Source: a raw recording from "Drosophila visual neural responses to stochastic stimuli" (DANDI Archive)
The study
The authors image neurons of the motion-detection circuit in the optic lobe of living fruit flies by two-photon microscopy during visual stimulation. They alter ion channel expression in single cell types to ask how the timing of inputs to the direction-selective T4 (light edges) and T5 (dark edges) cells sets speed tuning.

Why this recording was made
It is one of many, from control and manipulated flies, collected to measure visual responses of individual cell types. This female expresses RNAi against the calcium channel cacophony in the inhibitory amacrine cell CT1. The single grey panel shows GCaMP6f (brighter when calcium rises) in CT1 terminals in the lobula, excited at 930 nm. The clip covers 0 to 59.69 s in 195 frames, each averaging 4 raw frames (about 0.31 s) of a longer session, so faster changes are blurred. Times assume 13 Hz; the series header says 3 Hz, taken to be an error. The stimulus during the clip is not stored. Stored frames appear already motion-corrected (possible black margins or jumps); 1 px smoothing, fixed contrast, enlarged 2x, no bleaching correction. Horizontal stripes or uniform flicker are probably stray stimulus light. Scale and orientation are unknown. The clip was not chosen for its content and may be uneventful.

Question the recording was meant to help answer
How does calcium in CT1 lobula terminals vary over time during visual stimulation when cacophony is targeted by RNAi, compared with control flies?

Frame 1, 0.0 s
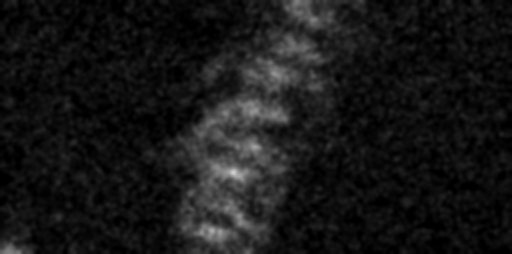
CT1 is a single, very large amacrine cell in each optic lobe, and this band is a row of its lobula terminals, one small arbor per visual column. Other work shows that thin neurites join these terminals and isolate them electrically, so each can follow local contrast almost as a separate unit. In the lobula they are driven mainly by Tm9, which signals light decrements, and they are thought to release GABA onto T5 dendrites, supplying the delayed inhibition that helps T5 choose a direction. Depolarization normally opens voltage-gated calcium channels, including cacophony, the Cav2-type channel that couples voltage to transmitter release. RNAi should leave fewer of these channels in CT1, so the experiment asks whether terminal calcium becomes smaller or differently timed; how much channel remains cannot be read from the image.

At the start, GCaMP6f reports modest, uneven calcium along the band: clustered terminals are separated by darker gaps, and a few compact spots stand out toward the lower part of the row. Those spots could be more active terminals, but denser membrane, more indicator or better focus would look the same. With the stimulus unknown, one frame cannot separate rest from response, so this serves as the reference pattern.

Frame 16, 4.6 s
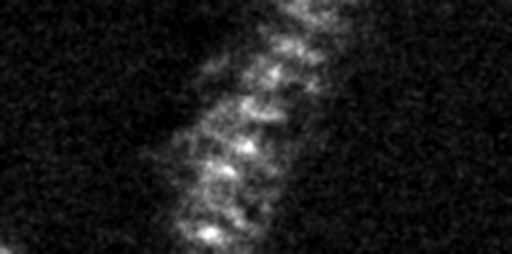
Calcium rises gradually in the CT1 terminals through the second half of this interval. The row flickers without trend until about 2.8 s; from about 3.1 s the two mid-row terminals and the one near the lower end climb steadily, the terminals above gain more slowly, and by 4.6 s the three lower sites are clearly brightest, with the row about a third above its starting level. The surrounding dark neuropil hardly brightens, so the gain is not stray stimulus light, although a faint flicker of such light begins there at about 3.2 s, hinting that a stimulus has just started. A slight focus shift could still mimic part of the gain, since the tissue moves a little.

If the rise is real, the terminals were probably depolarized by cholinergic Tm9 input, with calcium entering through remaining cacophony or other channels. Gains shared along the row would suit a stimulus covering many columns, while the earlier start of the mid-row sites is consistent with partly independent units. The brightest sites keep their places throughout, so the initial pattern probably reflects fixed differences in membrane or indicator, with calcium changes riding on top.

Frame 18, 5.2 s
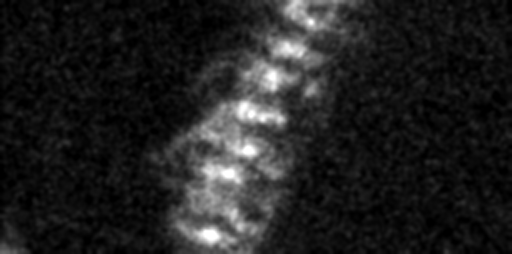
The calcium rise now takes in most of the CT1 row. The elongated terminal just above the two mid-row sites, only moderate at 4.6 s, brightens sharply by 4.9 s and holds at 5.2 s. The terminals above it also gain, and the topmost cluster is stronger by 5.2 s. Because the gain persists and is shared while the surrounding neuropil stays dark, a calcium response is now more likely than a brief focus shift, although slight movement continues.

The upper terminals seem to follow the lower ones by a frame or so. An edge crossing neighbouring columns could recruit them in sequence through Tm9, but the lower sites are near the display ceiling, so their further rise may be hidden. The gaps between terminals remain dark, consistent with local calcium entry in each unit. Calcium can evidently still rise despite the RNAi, probably through residual cacophony, other calcium channels or calcium-permeable nicotinic receptors; whether the rise is reduced needs control flies.

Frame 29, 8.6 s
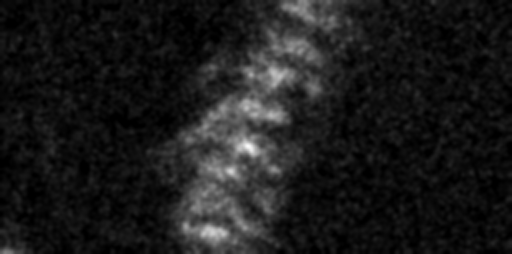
Calcium in the CT1 terminals falls back after a plateau of roughly two seconds. Most of the row stays bright until about 6.8 s. The lower of the two mid-row terminals then dims by about 7.4 s, the elongated terminal above it weakens by 8.0 s, and by 8.6 s most of the row is dimmer, including the upper terminals. The other mid-row terminal and the one near the lower end keep the strongest signal.

A plateau this long suggests maintained depolarization, which would fit Tm9, known from other work for slow, sustained responses. The decline is probably slower than GCaMP6f unbinding alone, so it more likely tracks waning drive, with pumps and buffers clearing calcium as entry falls. A light increment reducing Tm9 release is one possible cause. The uneven timing again fits semi-independent terminals, although the softer outlines at 8.6 s mean a focus shift could exaggerate the last drop. Whether cacophony knockdown alters this time course needs control flies.

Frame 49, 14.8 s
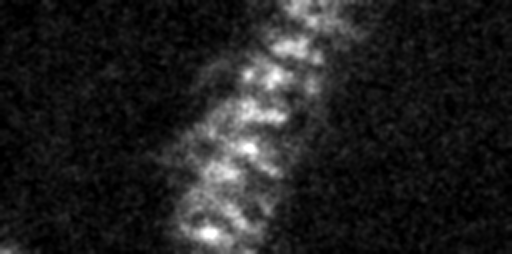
Calcium in the CT1 terminals sinks to a trough and then rises again along the whole row, so the terminals appear to have completed one response and begun another. The row drifts down to its floor by about 11.1 to 11.7 s, when even the lower mid-row site and the one near the lower end are subdued, and stays there until about 13.2 s. Gains then start at 13.5 s, and by 14.8 s nearly every terminal is clearly brighter while the surrounding neuropil stays dark.

This recovery argues that bleaching or lasting focus loss did not cause the earlier dimming. The two rises begin about 10.2 s apart, and each time a faint flicker of stray light in the dark surround begins with them. A repeating visual stimulus is therefore the likeliest trigger, probably acting through Tm9, although two events cannot establish a period. Upper and lower terminals now rise within a few tenths of a second of each other, giving little support to an edge recruiting them in sequence. The same sites respond again, so the knockdown terminals retain repeatable calcium entry; its size relative to controls remains unknown.

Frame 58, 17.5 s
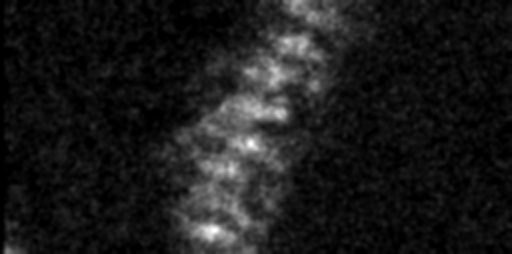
Calcium in the CT1 terminals peaks and begins to fall again, so the second response, like the first, is held for only a second or two. The row is strongest around 15.1 to 15.4 s, when the cluster above the elongated terminal and the lower mid-row terminal are near their brightest. The lower mid-row terminal then weakens by about 15.7 to 16.0 s, and the upper terminals fade from about 16.3 s. The other mid-row site and the one near the lower end keep more signal.

The lower mid-row terminal also dimmed early in the first response. This could reflect its column's input ending sooner or faster local clearance, but it partly rebrightens at 16.3 s and again at 17.2 s, so slight movement may contribute. Faint stray-light flicker continues through this decline, so calcium is probably falling while the stimulus is still on. That would suit adapting drive, probably from Tm9, or channel inactivation, with pumps removing calcium, better than the stimulus simply ending. If transmitter release follows calcium, inhibition of T5 would now be easing. Two similar responses strengthen the case for repeatable drive, but not for any specific cacophony effect.

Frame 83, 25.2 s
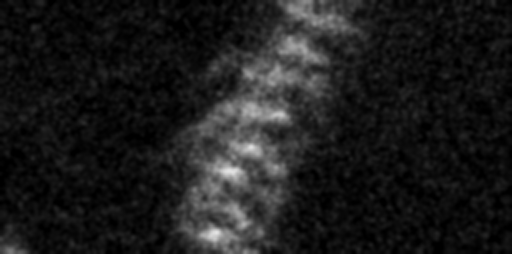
Calcium in the CT1 terminals completes its fall, then makes a third, weaker rise with two humps. The row is dimmest near 19.7 to 20.0 s. Both mid-row sites and the terminals above them recover together from about 20.6 s and are raised by 21.5 to 22.2 s, sag at 23.4 s, then gain again at 24.0 s. Neither hump exceeds about half the size of the earlier responses, suggesting weaker depolarization.

The two humps may have different causes. The second comes as stray-light flicker resumes in the dark surround at about 23.5 s, 10 s after the second response began, so it fits the next presentation of a repeating stimulus, probably acting through Tm9. The first starts about 2 s after that flicker had stopped, so it may be a delayed response to stimulus end, or activity arising within the circuit or CT1 itself. Calcium still raised from it might explain why the second hump adds little. By 25.2 s the upper terminals and the upper mid-row site have softened, while the lower mid-row terminal remains bright. Since that terminal faded early in both previous responses, fixed faster clearance there now looks less likely than changing column input, although slight tissue movement could contribute. Calcium entry remains repeatable under the knockdown.

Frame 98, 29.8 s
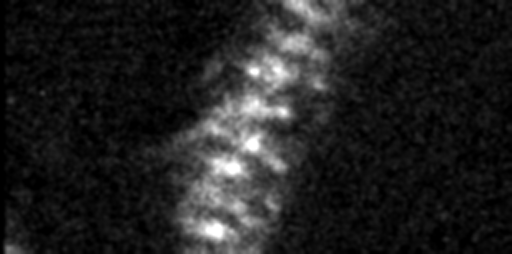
Calcium in the CT1 terminals completes its third decline, stays low for about three seconds, then climbs steeply along the whole row. From 25.8 to 28.9 s the terminals stay subdued, with the upper mid-row site slightly stronger at 28.0 to 28.3 s while the lower one fades, and the row dips to its lowest at 29.2 s. Calcium starts up at 29.5 s, and by 29.8 s both mid-row sites, the elongated terminal, the terminal near the lower end and those above are all much brighter.

Most of the climb takes about half a second, the steepest so far. It begins about a second after stray-light flicker has faded from the dark surround, so it does not coincide with the apparent start of a stimulus. A response to stimulus end is possible, but so is an event shared across the row that arises in the circuit or within CT1, since Tm9 input to separate columns would not obviously recruit them all at once. A dark margin shows that the tissue moved, but the margin is already present at 29.2 s, when the row is darkest, so movement alone is an unlikely cause; the next frames must show whether the gain lasts. If real, its strength argues against progressive run-down of calcium entry in the knockdown terminals.

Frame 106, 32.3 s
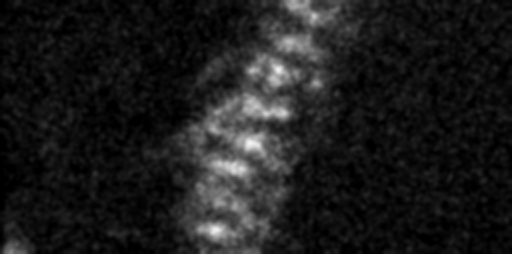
Calcium in the CT1 terminals peaks at about 30.2 s, the highest level so far, then falls without the longer plateau seen in the first response. The jump at 29.8 s persists and strengthens across the whole row, including the elongated terminal and those above it, so a calcium response now looks more likely than a momentary gain in focus, although the tissue still shifts slightly.

The peak is largely held to 30.5 s, about half of the gain is lost by 31.1 s, and the row then pauses until about 32.0 s before dimming further at 32.3 s. The quick first drop could reflect a brief depolarization ending, with calcium clearance and GCaMP6f unbinding setting the fall; the pause suggests that some drive remains. Channel inactivation is another possibility. The whole event unfolds while the dark surround shows little stray-light flicker, so it probably falls between stimulus presentations: a response to stimulus end, or spontaneous activity, would fit better than ongoing stimulation. The lower mid-row terminal keeps a bright core until about 31.4 s, then fades, again arguing against fixed faster clearance there. The different shape does not isolate an effect of cacophony knockdown.

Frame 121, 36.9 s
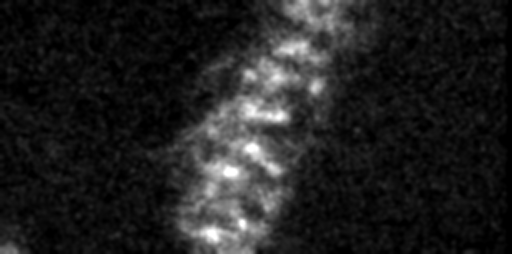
Calcium in the CT1 terminals settles without emptying fully, then makes a fifth rise in two steps. The row is weakest around 32.9 to 33.2 s, still above the floor it reached at 29.2 s. A small gain peaks at 34.2 to 34.5 s and partly fades by 35.1 to 36.0 s. The terminals then climb from 36.3 s, and by 36.9 s both mid-row sites, the elongated terminal and those above are clearly brighter, probably because depolarizing drive has strengthened and reopened calcium entry.

Stray-light flicker returns to the dark surround at about 33.7 s, 10 s after it last resumed, so the small gain fits the start of another stimulus presentation, perhaps through Tm9. The main rise comes over two seconds later. The strong fourth event may have left the terminals or their inputs less responsive, or the effective part of the stimulus may have come late; the movie cannot tell these apart. A dark margin accompanies the brightening at 36.9 s, and fine processes beside the upper mid-row site sharpen, so tissue movement into focus may contribute. Persistence over the next frames would favour a real response. Recovery still argues against run-down under cacophony RNAi, but says nothing about response size relative to controls.

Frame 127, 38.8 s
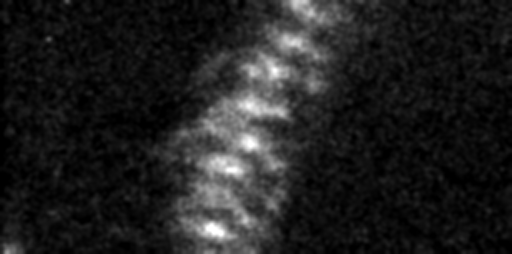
Calcium in the CT1 terminals stays high for about two seconds, so the fifth rise is now better explained by a real response than by a momentary move into focus. Both mid-row sites, the elongated terminal and the one near the lower end keep gaining from 36.9 s to 37.8 s, when the lower mid-row site is at its brightest. The cluster above the elongated terminal is strongest at 37.8 to 38.2 s, and the mid-row sites are slightly weaker by 38.2 s. Held calcium suggests maintained depolarization, probably by Tm9, with entry roughly balancing clearance. This resembles the earlier plateaus more than the brief fourth response.

Much of the row dims at 38.5 s, most clearly that upper cluster, but several terminals partly recover at 38.8 s. Their changed, smeared outlines then point to tissue movement, so the dip cannot yet be read as the start of decline. Sustained entry evidently remains possible under cacophony RNAi, through residual or other channels.

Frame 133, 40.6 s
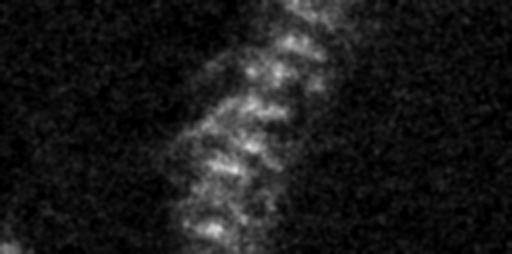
Calcium in the CT1 terminals holds until about 39.1 s and then falls along the whole row, ending the fifth response after a plateau of roughly two seconds. Both mid-row sites, the elongated terminal and the one near the lower end brighten again at 39.1 s, so the dip at 38.5 s was probably tissue movement or a brief fluctuation rather than the start of decline.

Most of the loss comes between 39.1 and 40.0 s, and the row then levels off through 40.6 s. This faster early drop would fit Tm9 drive being withdrawn fairly abruptly, with pumps and GCaMP6f unbinding setting the fall. The lower mid-row site is already weak and diffuse at 39.7 s while the upper one keeps a bright core, which could mean local differences in input, but shifting outlines limit that reading. Fine processes beside the elongated terminal stay visible as it dims, arguing against focus loss alone. Any cacophony effect on this decay still needs controls.

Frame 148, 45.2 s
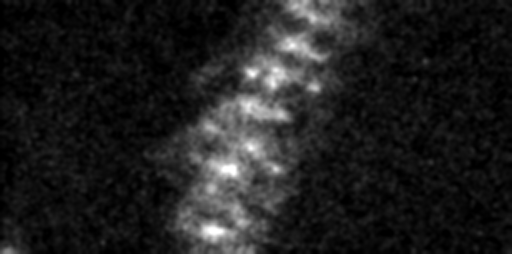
Calcium in the CT1 terminals drains to the deepest trough so far and then rises a sixth time along the whole row. The levelling at 40.6 s was not the baseline: after a short-lived gain in the lower mid-row site at 41.2 s, nearly every terminal fades until about 43.1 s, slightly below its level at the start of the clip, while the upper mid-row site keeps a core. This slow tail suggests that some depolarizing drive outlasted the fast early drop, or that the remaining calcium was cleared slowly.

Recovery begins at about 44.0 s, and by 45.2 s both mid-row sites, the elongated terminal and those above are much brighter. This staged climb fits returning drive better than a single jump into focus, although the upper mid-row site is smeared by movement at 44.3 s. It starts as stray-light flicker returns to the dark surround at about 43.9 s, and lies on the same roughly 10 s grid as the first and second rises. A stimulus presented about every 10 s, probably acting through Tm9, is therefore likely, with the fourth event falling between presentations. Calcium entry still shows no obvious run-down under cacophony RNAi.

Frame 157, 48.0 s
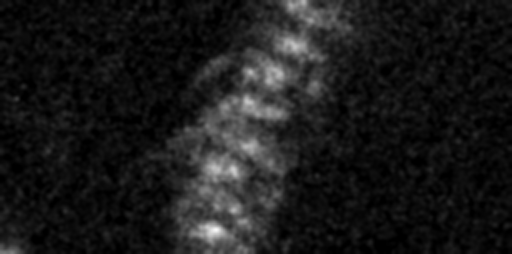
Calcium in the CT1 terminals peaks at about 45.5 s and then drains gradually, so the sixth response has little plateau but also lacks the abrupt early drop of the fourth. At the peak both mid-row sites, the elongated terminal and the cluster above it are all strongest. The mid-row sites are already weaker by 46.2 to 46.8 s, while the terminal above that cluster stays bright until about 46.8 s. By 48.0 s the whole row is dimmer but still distinct.

A decline over more than two seconds is probably slower than GCaMP6f unbinding alone, so it suggests Tm9 drive tapering while pumps clear calcium. The uneven timing suits semi-independent columns, though slight movement blurs the comparison. A thin curved process beside the upper cluster becomes clearer as the terminals dim, which argues against overall focus loss but could reflect a small shift of plane. Variable response shapes remain uninterpretable for cacophony without controls.

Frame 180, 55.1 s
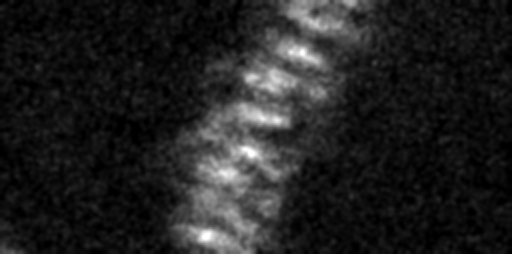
Calcium in the CT1 terminals finishes its sixth decline, stays low for more than four seconds, then rises a seventh time along the whole row. The terminals reach their floor by about 49.5 s and remain there until 53.8 s, with only small, uneven changes; at 50.5 s the elongated terminal, the mid-row sites and the one near the lower end are all subdued. Gains start at 54.2 s, and by 55.1 s both mid-row sites, the elongated terminal and those above are much brighter, probably because depolarizing drive has returned and reopened calcium entry.

This rise starts about 10.3 s after the sixth, together with renewed stray-light flicker in the dark surround. It therefore supports a stimulus repeating about every 10 s, probably acting through Tm9, rather than variable timing. The long, nearly flat low period also shows that the terminals do not oscillate on their own continuously. The row has shifted slightly, and the curved process beside the upper cluster fades as the terminals sharpen, so a change of plane may enlarge the jump; persistence would settle this. The brightness again shows no obvious run-down under cacophony RNAi.

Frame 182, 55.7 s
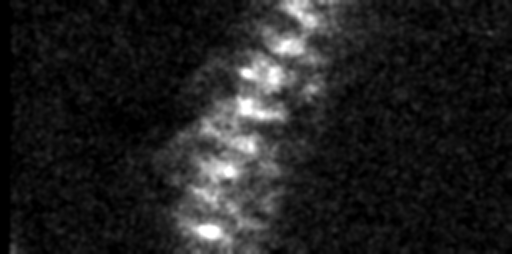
Calcium in the CT1 terminals stays high and climbs further at several sites, so the seventh rise is now better explained by returning depolarization, probably through Tm9, than by a momentary move into focus. From 55.1 to 55.7 s the cluster above the elongated terminal, the lower mid-row site and the one near the lower end gain, while the upper mid-row site loses some of its sharp peak.

The elongated terminal's brightest spot moves from one end at 55.1 s to the other by 55.4 s and stays there. Calcium could be entering unevenly within one arbor, but the tissue shifts at the same time, with a dark margin at 55.7 s, and the cluster above resolves into separate spots. A slightly different plane through the arbors is therefore the likelier cause, and it may exaggerate some local gains. Calcium entry remains strong late in the clip, but only controls can show whether cacophony RNAi reduced it.

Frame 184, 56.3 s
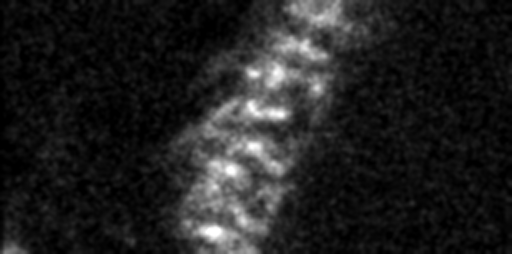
Calcium in the CT1 terminals probably stays raised, but the tissue moves to a different plane between 56.0 and 56.3 s, so the response itself is hard to follow here. The terminal above the cluster spreads from a compact spot into a dimmer oblique streak, and the topmost one becomes broad and diffuse. Meanwhile a thin oblique process sharpens beside the elongated terminal, and a mesh of fine branches appears between the lower mid-row site and the one near the lower end. Gains and losses of shape at once, within a single averaged frame, suit a new section through the arbors better than calcium spreading into neurites.

The elongated terminal now has bright spots at both ends, supporting the earlier view that its shifting hot spot came from a change of plane. Both mid-row sites and the lower-end terminal remain bright, consistent with continued depolarization, probably through Tm9. Dimming at the upper sites cannot yet be called the start of decline.

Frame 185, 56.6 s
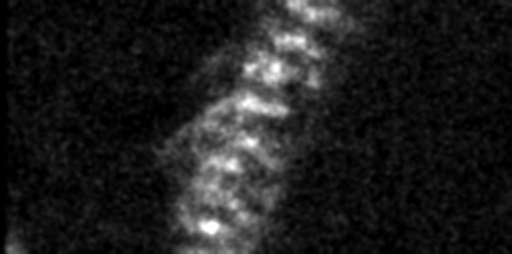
Calcium in the CT1 terminals remains raised more than two seconds after the seventh rise began, but the first decline now shows along the row, which loses nearly a tenth of its signal in this step. The terminal above the cluster becomes compact again and the topmost one regains structure, so the change in their shape at 56.3 s was probably a change of plane. Neither regains its earlier brightness, however, so some calcium loss at these upper sites cannot be excluded. The lower-end terminal keeps a strong core, suggesting that depolarizing drive, probably from Tm9, has not fully ended.

Both mid-row sites are slightly weaker, the upper one's side branch fades, and the mesh below them dims. Drive could be easing in those columns, but a dark margin shows that the tissue moved again, so section and calcium cannot be fully separated here. The elongated terminal now forms a continuous bar, brightest at the end that appears to meet the oblique process. That process may be a neurite joining this terminal to the rest of CT1, although overlap could look the same.

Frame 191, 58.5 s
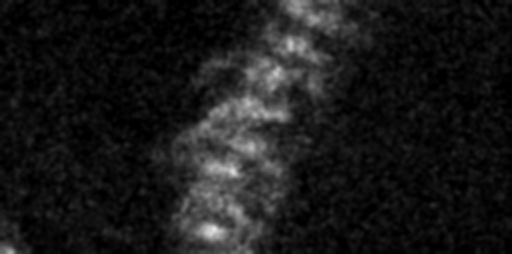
Calcium in the CT1 terminals now falls along the whole row, ending the seventh response after a plateau of about one and a half seconds. The elongated terminal, the two-spot cluster above it and both mid-row sites stay fairly bright at 56.9 s. The cluster loses much of its peak by 57.2 s, then the row fades more gradually through 58.5 s, when the lower mid-row and lower-end terminals are strongest. At 58.2 s the elongated terminal is sharply outlined yet clearly dimmer, so calcium loss explains this better than defocus, despite continued movement.

Faint stray-light flicker continues in the dark surround as calcium falls, as it did during the second response. The decline therefore probably reflects adapting drive from Tm9, or calcium-channel inactivation, while pumps clear calcium, rather than the stimulus ending. The oblique process stays visible as the terminal dims, and by 58.5 s the two look continuous and similarly bright. This modestly supports a connecting neurite whose signal changes less than the terminal's, though overlap remains possible. Response and recovery persist late in the clip under cacophony RNAi; whether either is altered needs controls.

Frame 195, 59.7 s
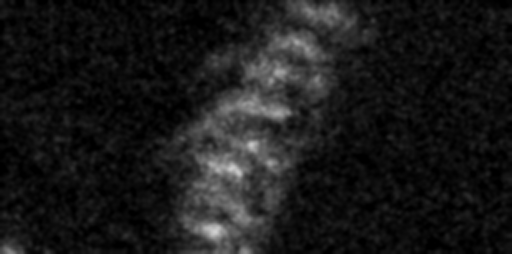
Calcium in the CT1 terminals stays fairly low to the end of the clip, with the seventh response largely over and no eighth rise visible. After a brief gain at 58.8 s, mainly in the upper terminals, the row drifts down to 59.7 s but remains above its deepest troughs, so some extra calcium is still present. The lower mid-row site and the lower-end terminal keep the brightest cores, while the upper mid-row site alternates between a streak and a compact spot, as expected if tissue movement changes the section. Depolarizing drive, probably from Tm9, appears weak, with pumps having cleared most of the extra calcium.

The oblique process fades by 59.7 s while the elongated terminal dims less. This weakens my suggestion that the process has the steadier signal; a change of plane could explain both its continuity and its fading.

Across the clip, seven rises with full or partial recoveries show that calcium entry remains repeatable under cacophony RNAi, through residual or other channels. Four begin with stray-light flicker about every 10 s, whereas two begin between flicker periods, so not every rise need be evoked directly. Whether any is smaller or slower than normal needs matched controls and the recorded stimulus timing.

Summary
CT1 is one large amacrine cell whose lobula terminals, one per visual column, behave almost as separate units. Other work shows that Tm9 is their main input (PMC6338461), that they respond to dark bars over only about 5° (PMC8371135), and that they probably inhibit T5 dendrites. GCaMP6f reports their calcium, which depends on entry through voltage-gated or other channels balanced against clearance.

From a modest, uneven start (0.0 s), calcium rose seven times along most of the row, beginning near 3.2, 13.4, 20.5, 29.4, 36.1, 43.9 and 54.2 s. Fluorescence roughly doubled at most peaks. The third rise was weaker and double-humped (22.2 and 24.0 s), the fourth was the fastest and brightest (30.2 s), and a small gain near 34.5 s preceded the fifth. Troughs came near 11.7, 19.7, 29.2, 33.2, 43.1 and 50.5 s, and calcium was fairly low at 59.7 s.

Faint stray-light flicker in the dark surround probably marks stimulus presentations of about 5 s every 10.2 s, starting near 3.2, 13.4, 23.5, 33.7, 43.9 and 54.1 s. The first, second, sixth and seventh rises begin with it, so stimulus-driven input, probably Tm9, is likely for these. The third and fourth begin between presentations and need another explanation. Tissue movement altered local detail, but shared, persistent changes favour real calcium responses.

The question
The movie answers the question partly. Calcium in CT1 terminals exposed to cacophony RNAi still rises and recovers repeatedly, often at the apparent stimulus onset, with no obvious run-down. Rises usually take about a second or less, and most falls take two seconds or more. In the second and seventh responses calcium falls while the flicker continues, suggesting adaptation or channel inactivation.

It does not settle the comparison with controls. Three other RNAi flies also show large rises shared along the row, one to three a minute, though not at every presentation. One control fly with a clear terminal row shows none of similar size, and its terminals fluctuate largely independently (median correlation about 0.1, against 0.9 here). That is a hint only: it is one dim recording from early in its session with no detectable stimulus flicker, and the other control's view contains no clear terminal row. There is no stimulus record or measure of knockdown, the brightest spots reach the display ceiling, and averaging over 0.31 s hides faster kinetics. Reduced, slowed or unchanged visual responses all remain possible.

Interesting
First, most terminals rise nearly together despite their known electrical isolation: one shared pattern accounts for about 90% of their variation. A wide stimulus is the simplest cause for the rises that start with the flicker; shared network input or spread within CT1 is possible. I am confident of the shared rise, but not its source. Stimulating single columns, or recording in darkness, would separate these.

Second, the fourth response, the strongest, starts about a second after the flicker ends, and the third also starts between presentations. They could be responses to stimulus end or activity arising within CT1 or its circuit, perhaps favoured by the knockdown. I am fairly sure of the timing relative to the flicker, not of the cause. The recorded stimulus, and long recordings without stimulation in RNAi and control flies, would test this.

Third, neighbouring terminals sometimes decline at different times. The lower mid-row site fades early near 7.4 and 16.0 s but stays bright at 25.2 s, so changing column input seems likelier than fixed faster clearance. My confidence is low because the tissue moves. Volumetric imaging with a calcium-insensitive second label, plus receptive-field mapping, would test it.

